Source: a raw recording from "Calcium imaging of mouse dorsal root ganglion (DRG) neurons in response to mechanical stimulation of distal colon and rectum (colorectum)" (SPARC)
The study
The authors image whole DRGs ex vivo, still connected to the colorectum, applying mechanical and then chemical stimuli to the gut to characterise colorectal sensory neurons and locate them among the ganglia.

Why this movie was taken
It is one of many routine recordings, not chosen for what it shows, and may be uneventful. It films an L1 DRG of a female mouse, 21.7 weeks, zymosan group (treatment details not given). VGLUT2 sensory neurons express GCaMP6f (brighter when calcium rises); only a small share of a ganglion's neurons serve the colon. The stimulus, read from the file name, is fluid flow along the colorectal lining (mucosal shear); onset times are not recorded. Widefield, 175 frames, 0 to 34.8 s, one in 12 of 2100 kept, so brief events can be missed. Scale unknown; the record's pixel size and frame rate don't fit this file. Top: fluorescence as deposited, reduced in size. Bottom: same field, aligned, each spot's rise over baseline relative to its surroundings (black none, white 5%), lightly smoothed in space and time, one contrast throughout. It hides field-wide changes; focus shifts, movement or drifting debris can light it up, and rings or crescents during shifts are probably dust on the optics.

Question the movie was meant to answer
Do any cells in this ganglion change calcium during the recording, and if so where, when and for how long?

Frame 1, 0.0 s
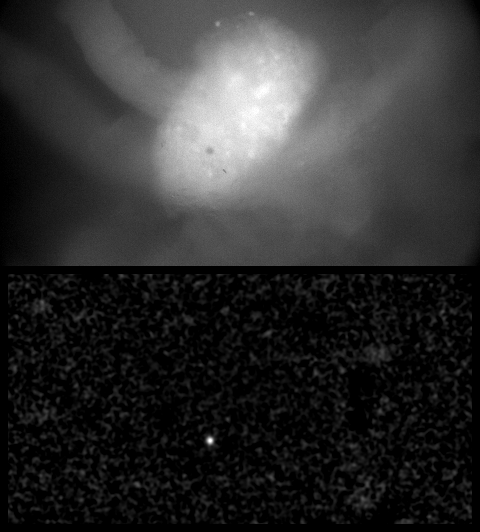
The L1 dorsal root ganglion is a packed cluster of sensory cell bodies, seen here as the bright oval with paler nerve or root trunks leaving it. Each neuron sends one axon branch to the periphery and another to the spinal cord; for a few cells, the peripheral branch ends in the colorectum. Flow along the gut lining could deform such endings and open mechanosensitive channels. Spikes would then travel toward the cord and can invade the soma, where voltage-gated channels admit calcium and brighten GCaMP6f in VGLUT2 neurons. The soma is thus a delayed readout of firing, and the experiment asks which cells report shear, in tissue that zymosan may have sensitised.

Most of the ganglion appears quiet relative to baseline. Its strong glow reflects resting GCaMP6f and tissue autofluorescence, blurred together from many depths, so bright somata need not be active. One compact spot near the ganglion's lower end, at a small bright soma-like point, already stands well above its baseline. It is probably a neuron with raised calcium, either firing spontaneously or caught during an earlier response; without stimulus timing, one frame cannot separate these. Its time course should help distinguish a calcium transient from debris or a focus change.

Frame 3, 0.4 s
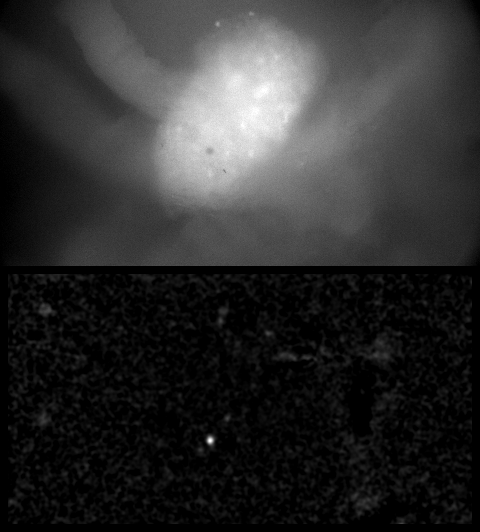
The neuron near the ganglion's lower end keeps its calcium raised, with its spot as compact and nearly as strong at 0.4 s as at the start. GCaMP6f follows calcium over a few tenths of a second in other neurons, but clearance in DRG somata can take longer: with the slower GCaMP6s, signals after brief spike trains decayed with a time constant near 2.6 s (PMC6709205). A plateau this short therefore fits either continued firing or slow clearance after an earlier burst. It does not yet establish a transient, because neither a rise nor a fall has been seen. The spot stays on the same soma-like point, which argues against drifting debris.

A few much fainter points also stand out within the ganglion, one coinciding with a small bright soma close to the active cell. They could be neurons slightly above baseline, but background noise dropped after the first frame, which may simply have unmasked them. I would not call them new responses. Faint patches over the nerve trunks and outside the ganglion probably reflect tissue movement or focus. Most neurons remain quiet.

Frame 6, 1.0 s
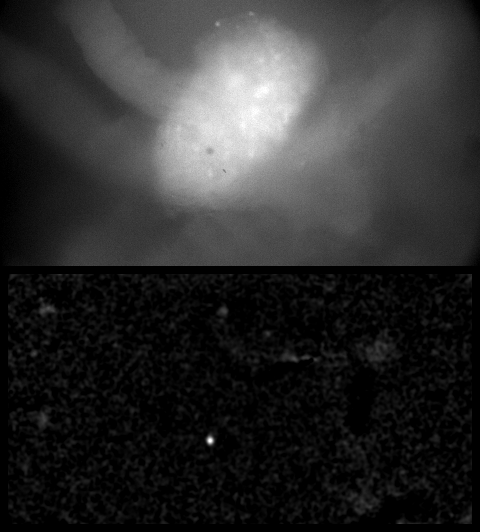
The same neuron near the ganglion's lower end still holds its calcium well above baseline at 1.0 s. Its spot is perhaps slightly smaller than at 0.4 s, but that difference is too small to call a decline. Staying high for a full second makes a single isolated spike unlikely: in mouse DRG in vivo, one-spike signals decayed with a time constant of about 0.7 s even with the slower GCaMP6s (PMC5898788). Repeated firing, or slow calcium extrusion and buffering after an earlier burst, would fit better. Without an onset, neither can be tied to shear.

The faint signal at the small soma nearby has sunk toward the background, so it was either a very weak decay or noise, and it is too small to call a response. A dim point near the ganglion's upper end persists and may be edging up, at only about 1% over baseline. The streak along the ganglion's flank now has a broader dark band beside it, a pairing that suggests slight tissue movement or an optical artefact rather than calcium. No further neuron has been recruited.

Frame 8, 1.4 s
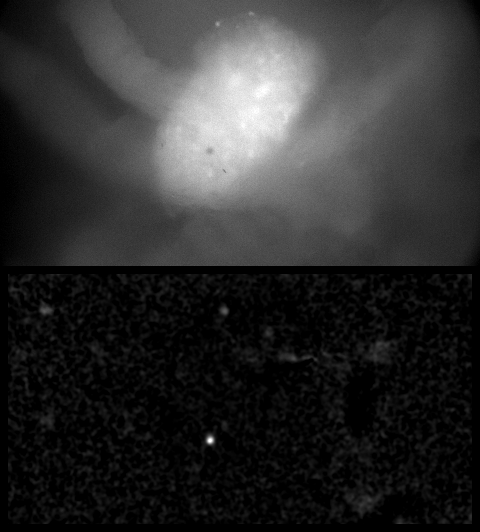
The neuron near the ganglion's lower end still holds its calcium above baseline, with no clear rise or fall through 1.4 s. Its spot is a little rounder, but that change is no larger than frame-to-frame variation. Because the display tops out at a 5% rise, modest changes at its centre could be hidden. The plateau still fits ongoing firing or slow clearance, and a later fall would show that the cell was in a transient.

No other neuron has clearly joined it. The dim point at the ganglion's upper margin looks slightly crisper and stays in place, so it could be a weakly active or out-of-focus soma, but its change is too small to count as a response. The dark band beside the flank streak has mostly faded within 0.4 s while the streak remains. That supports a slight tissue shift there rather than calcium in a cell.

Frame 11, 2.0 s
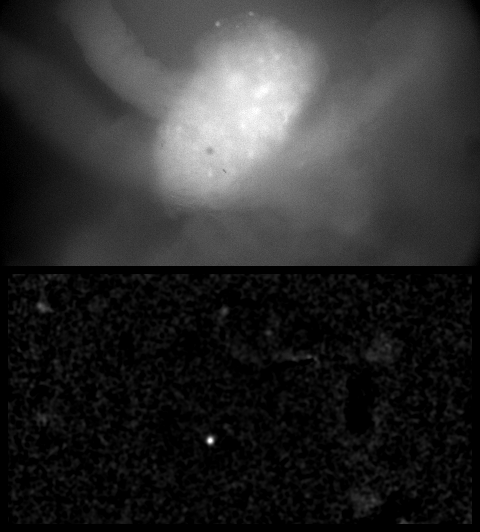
The neuron near the ganglion's lower end still holds its calcium above baseline at 2.0 s. Its spot stayed equally compact and fixed on the same soma-like point throughout the interval, with no fall that would reveal clearance. Its soma also keeps a steady contrast in the raw fluorescence, about 8–10% above its surroundings, so the display ceiling is not hiding an obvious decline. Two seconds without visible decay makes slow clearance after one brief burst less comfortable and tilts me slightly toward continued firing or sustained calcium entry. Nothing ties this activity to shear.

The dim point at the upper margin has weakened gradually since 1.4 s, so it may be a small calcium decay or a slight focus change; it still does not qualify as a response. The flank streak is also fainter, while diffuse patches over the nerve trunks persist without the shape of a soma. No additional neuron has been recruited.

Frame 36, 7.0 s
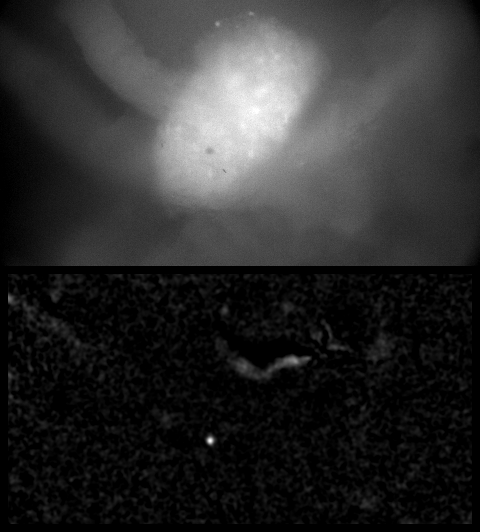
The neuron near the ganglion's lower end still holds its calcium above baseline at 7.0 s, with its spot compact and fixed on the same soma. Its contrast in the raw fluorescence is also nearly unchanged since the start, so the display ceiling is not hiding a substantial decline. Seven seconds without a clear fall makes clearance after one brief burst a poor explanation; repeated firing or sustained calcium entry fits better. The spot looks slightly smaller in the last fraction of a second, but that coincides with tissue movement, so I would not call it decay.

From about 5.6–5.8 s, the tissue itself starts to shift. A band along one nerve trunk brightens by 6.2 s and is largely replaced by darkness at 6.8 s, while a crescent with a dark flank appears across the ganglion. Calcium in axons or cell bodies should not reverse this quickly or follow such edges, so this is movement or defocus. A second shear recording of this ganglion also starts to move rhythmically at 6 s, whereas its two distension recordings show no sustained rocking. Flow in the attached gut therefore probably tugs the preparation, although no stimulus record confirms it. No further neuron has clearly responded.

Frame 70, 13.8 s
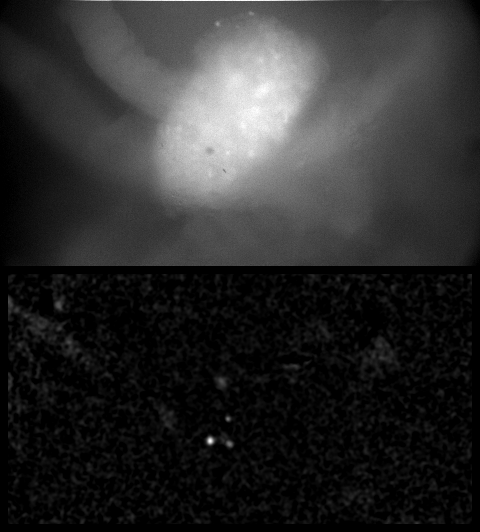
The neuron near the ganglion's lower end still has raised calcium at 13.8 s, with at most a slight sag since about 12 s. Its spot stays strong while the tissue rocks back and forth, so movement does not explain it; sustained firing or prolonged calcium entry still fits best.

Two small points close by are probably further neurons raising calcium. One, a small visible soma toward the ganglion's centre, rises weakly around 8.6 s, falls back, then rises again from about 12 s. The other, beside the active cell, emerges from baseline at 12.0–12.4 s and keeps climbing to 13.8 s. Neither follows the pulses of motion, and steady bright somata nearby keep their contrast, which argues against focus and favours modest firing. The second lies near a dark speck probably on the optics, but the speck stays put while the signal grows. A broad, faint patch on the active cell's other side peaks at 11–12.5 s and has faded by 13.8 s; it could be a soma below the focal plane. The dim point at the upper margin, weakly raised since the start, also drops out around 12 s.

The nerve-trunk band and crescent wax, reverse and return within about 2 s, as expected of repeated mechanical displacement, probably by pulsed gut flow.

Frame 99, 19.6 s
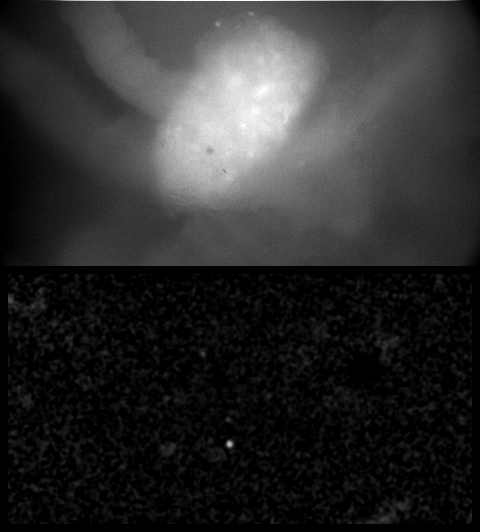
The first neuron's calcium falls most of the way back toward baseline while the cell beside it rises. The first cell has lost half its signal by about 16.2 s and three quarters by 17.8 s, and only a small remnant is left at 19.6 s. The decline bends over gradually rather than starting abruptly, so its firing probably tapered off while pumps and exchangers cleared the calcium.

The neighbour climbs to a first peak near 16.4 s, slides back by about a fifth of its rise to a low near 18.8 s, then starts up again by 19.6 s. Its position is fixed through these changes. Calcium that rises, sags and recovers over seconds, without following the quicker rocking, fits a firing rate that varies and makes this a convincing second active neuron.

The small soma toward the ganglion's centre peaks at about 14.6 s and is near baseline by 18.8 s, sharing the second cell's trough. Bright somata elsewhere in the ganglion keep nearly the same contrast throughout, so a general focus change does not explain the fading or the dip. The first cell falls while its neighbour is raised, which points to separate firing histories. The cells changed during the probable flow period, but shear remains an untested cause.

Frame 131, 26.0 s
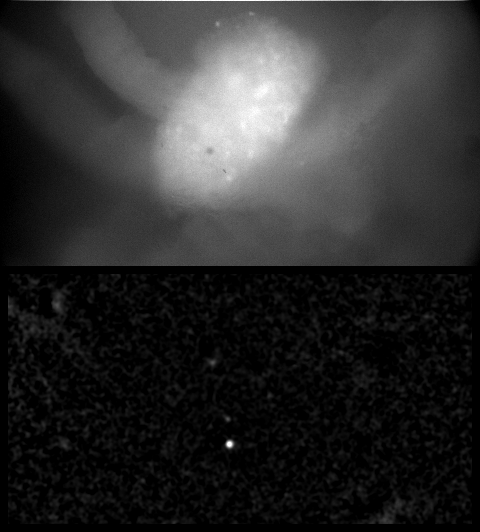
The second neuron, beside the optical speck, raises its calcium again from about 19.4 s and reaches a plateau by roughly 22 s, which it holds to 26.0 s. Its spot stays compact and fixed through the rocking, and its soma now stands out in the raw fluorescence too, about 13% above its surroundings. It has been elevated for about 14 s; a rise that levels off probably means repeated firing whose calcium entry has come into balance with clearance.

The small soma toward the ganglion's centre rises from the same trough, peaks near 22.4 s, and has lost about half of that rise by 26.0 s. It does not follow the pulses of motion and unchanging somata nearby keep their contrast, so this is a calcium transient in a third neuron. Its shared upturn with the second cell could reflect a common drive or chance.

The first neuron has reached baseline by about 21 s and has not relit. Two fainter points also come up, one toward the opposite flank from about 20 s and one higher in the ganglion from about 21.5 s, both near 1% and only possible responses. The nerve-trunk band swells and fades every 2–3 s as before, so it remains movement. Shear is still untested as the cause.

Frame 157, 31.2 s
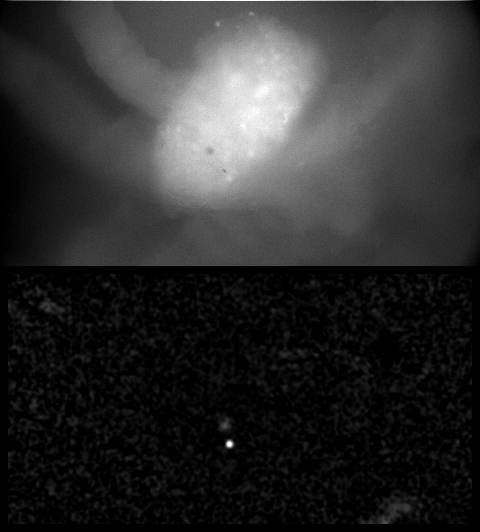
The second neuron, beside the optical speck, still holds its calcium high, about 19 s after it first emerged. Its spot stays as compact and strong as at 26.0 s, and its contrast in the raw fluorescence is flat as well, so the plateau is not just the display ceiling. Repeated firing that keeps calcium entry balanced against pumps and exchangers fits best. The first neuron has not relit, and the small soma toward the ganglion's centre completes its decay, reaching baseline by about 28 s. The three cells thus follow separate courses.

The tissue's rocking dies down, with the last detectable shifts near 29 s. A soft patch appears between the second neuron and the central soma at 30.0 s and is strongest near 31.2 s. It is about twice the area of the active soma, and another soft patch faded elsewhere about the time it appeared, but neither travels. With the tissue now still, movement is a poor explanation; a responding soma below the focal plane is possible. A small point toward the opposite flank peaks at 28.8 s and fades by about 30 s, a possible weak transient. The faint point higher in the ganglion fades over several seconds, which looks more like slow decay than a flicker but is still too weak to call. Shear remains untested as the cause.

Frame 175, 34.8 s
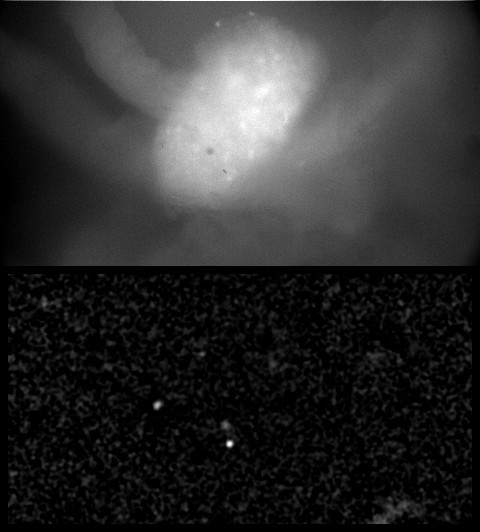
Another neuron probably joins late, on the ganglion's flank well away from the first two. Its spot begins to lift at 32.0–32.8 s, climbs until about 34.2–34.4 s and holds nearly level to 34.8 s, staying compact and in place. A rise spread over more than a second fits calcium building up during repeated spikes, though the smoothing in time also slows it. It appears in raw fluorescence as well, gaining several per cent over its surroundings. It sits at the tissue edge near a faint dark speck, and no soma was obvious there beforehand. However, the tissue is now still and the speck keeps the same darkness, so a displacement artefact is unlikely.

The second neuron stays high, now for about 22 s, and the first has not relit. The soft patch near the second neuron weakens by about 32 s, then returns at the same place by 33.6 s. Because the rocking has stopped, this is better explained by an out-of-focus soma changing calcium than by movement, though I hold that loosely. A faint point on the upper flank is too weak to call.

The recording thus contains convincing calcium changes in two neurons, one ending and one outlasting the movie, repeated smaller rises in a third, and a probable late onset in another. Most of the ganglion shows no local response, and without stimulus timing none can be assigned to shear.

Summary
The ganglion houses sensory somata whose peripheral axons reach targets including the colorectum. Spikes invading a soma admit calcium through voltage-gated channels and brighten GCaMP6f, and pumps and exchangers then clear it. Most somata showed no local change. One neuron near the lower end began with raised calcium, held it to about 13.8 s, lost half by 16.2 s and was at baseline by about 21 s. A close neighbour emerged at 12 s, peaked near 16.4 s, sagged until 18.8 s, then rose to a plateau from about 22 s that lasted to 34.8 s. Such plateaus probably reflect repeated firing or sustained calcium entry. A small soma toward the centre showed weaker, repeated rises, the largest from 19.4 to 28 s with its peak near 22.4 s. A spot on the flank rose from 32.0–32.8 s and persisted to the end.

The tissue rocked repeatedly from about 5.6 s, strongly until about 26 s and faintly until about 29 s, then was still. Bright somata elsewhere kept their contrast, so focus does not account for the cells' changes.

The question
Yes, some cells changed calcium. Two neurons near the lower end did so convincingly: the first was high at 0.0, 1.4 and 7.0 s and gone by 26.0 s, so its fall was seen but not its onset; the second was absent at 7.0 s and bright at 26.0 and 34.8 s, so its end was not seen. The central soma is a weaker third, active at about 8–9.5, 12–18 and 19.4–28 s. The flank spot at 34.8 s is a probable fourth; it lies near a dark speck without an obvious soma, but it arose in still tissue. Fainter points, including broad patches that may be deeper somata, remain unproven. Field-wide changes are hidden, brief events may be missed, and no response can be assigned to shear.

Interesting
1. The rocking probably marks the flow. A second shear recording of this ganglion rocks over almost the same period, from 6 to about 28 s, while its two distension recordings show only occasional jolts. The pulse interval is uncertain because the frames kept are sparse. On this reading the first neuron was active before flow, the second began about 6 s into it, the central soma's rises fell within it, and the flank spot appeared about 3 s after it stopped. Synchronised pump, pressure and gut video would test this.

2. Shear may not be needed for this activity. In a distension recording of this ganglion in the same focal plane, the second neuron and the central soma also raise calcium in the first 15 s, without rocking. Ongoing firing is therefore a serious alternative for them, and the second neuron's plateau outlasting the flow need not be afterdischarge. About 5% of DRG somata fluctuated spontaneously in vivo (PMC5898788). Stimulus-free recordings, repeated trials and a vehicle group would separate shear responses from background and test for zymosan sensitisation.

3. The neighbouring neurons overlap for several seconds, one rising while the other falls, and the second shares its trough and upturn near 19 s with the central soma. This may be coincidence or common drive. Signalling through satellite glia is a weak guess: neurons were dye-coupled to neighbouring cells' glia in mice of 8 months and older but not at 3 months (PMC9916822), and this mouse is about 5 months. Shuffled-timing analysis and gap-junction block would test it.

